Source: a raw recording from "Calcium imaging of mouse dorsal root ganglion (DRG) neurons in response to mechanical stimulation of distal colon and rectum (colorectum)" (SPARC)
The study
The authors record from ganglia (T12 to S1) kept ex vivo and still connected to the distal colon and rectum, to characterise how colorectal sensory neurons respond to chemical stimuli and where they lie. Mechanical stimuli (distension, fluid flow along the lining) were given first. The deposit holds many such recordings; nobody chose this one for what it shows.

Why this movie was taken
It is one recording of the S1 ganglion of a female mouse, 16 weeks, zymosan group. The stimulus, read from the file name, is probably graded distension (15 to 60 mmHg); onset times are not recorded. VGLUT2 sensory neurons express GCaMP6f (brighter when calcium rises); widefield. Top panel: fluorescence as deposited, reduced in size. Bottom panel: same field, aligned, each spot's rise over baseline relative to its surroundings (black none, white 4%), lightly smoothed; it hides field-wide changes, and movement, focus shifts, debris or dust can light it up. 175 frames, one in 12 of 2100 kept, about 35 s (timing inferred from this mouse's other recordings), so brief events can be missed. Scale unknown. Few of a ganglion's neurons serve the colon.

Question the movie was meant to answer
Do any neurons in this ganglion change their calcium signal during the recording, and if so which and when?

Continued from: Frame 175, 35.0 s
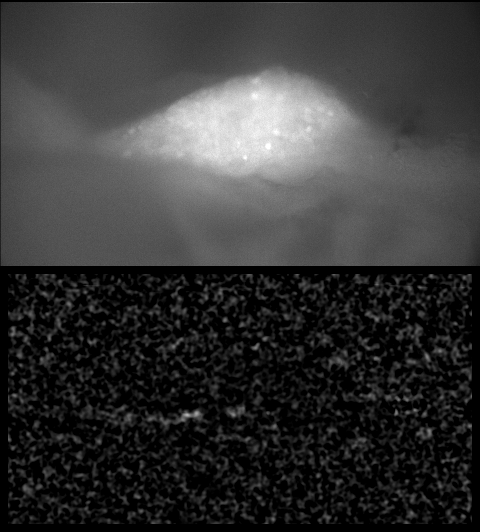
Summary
This S1 ganglion houses sensory neurons, a minority of which would carry signals from the colon and rectum. Stretch opens channels in their endings; spikes invading the cell body admit calcium, which brightens GCaMP6f. One dim soma, beside the brightest deeper soma, gave repeated brief transients of about 2%. The others showed no clear rise and decay over the diffuse glow.

The ganglion as a whole moved in four step-and-hold cycles: displaced at about 5.6, 12.1, 18.5 and 24.9 s, and returning at about 10.3, 16.7, 23.3 and 29.8–30.0 s. Each excursion was larger than the last, from about half a bright soma's width to nearly three, and the blur grew with it, barely visible at first. By 35.0 s the tissue was close to its starting position. The holds of nearly 5 s match the protocol published for this preparation, 5 s steps of 15, 30, 45 and 60 mmHg (PMC6513768). Another distension recording of this ganglion moves at nearly the same times, though less, while a fluid-flow recording lacks the cycle. Distension pulling on the ganglion is therefore probable, though pressure was not recorded. Halos, rims, crescents and streaks followed position, through blur and fixed optical marks.

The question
Partly answered: yes for one neuron, which is active but not clearly driven. Its transients peak at about 2.5, 4.1, 8.0, 12.5, 20.5, 24.6 and 27.4 s, with weaker ones near 11.1 and 34.4 s. Each clear one rises within about 0.4 s and fades over roughly a second. Two precede the first displacement, one falls between displacements, and only that at 12.5 s closely follows a step. The same spot also fires in the fluid-flow recording, so ongoing spontaneous activity is the best reading. A second spot near the lower margin, toward the blunter end, fluctuated about half as much and is not convincing.

No neuron brightened in step with the four holds. The crescents at 14.5 s and the broad patches at 24.9 s each have a dark copy that moves further away as the displacement grows, as fixed shadows would. In an L6 recording of this series, firing neurons brighten by 5 to 18%; nothing like that occurs here. Still, brief, deep or blurred responses could be missed, and a few of the brightest somata are at the display's maximum, which could hide a small rise. Absence of responding colorectal neurons is not shown.

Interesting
1. The ganglion's displacement grew step by step, so it may report how strongly the gut is pulled. I am confident of the movement and rhythm, and fairly confident of distension as the cause. Synchronised pressure recording, and repeating distension with the connecting tissue pinned, would test it.

2. One neuron fired apparently spontaneously in a ganglion from a zymosan-treated mouse. Spontaneous transients have been imaged in ganglia of mice with inflammatory pain (PMC11017743), but one cell without a control says nothing about zymosan, and whether it serves the colon is unknown. Counting such cells across zymosan and control ganglia, and blocking the pelvic nerve to see whether firing arises in the gut, would test it.

3. Nearly all somata showed no visible calcium rise while being displaced. Isolated sensory cell bodies can respond to mechanical stimuli (PMC12379057), so this tugging may be too gentle to excite them. Confidence is low, because blur could hide responses. Moving the ganglion by measured amounts with focus tracking, then applying high potassium to confirm that the cells can respond, would test it.

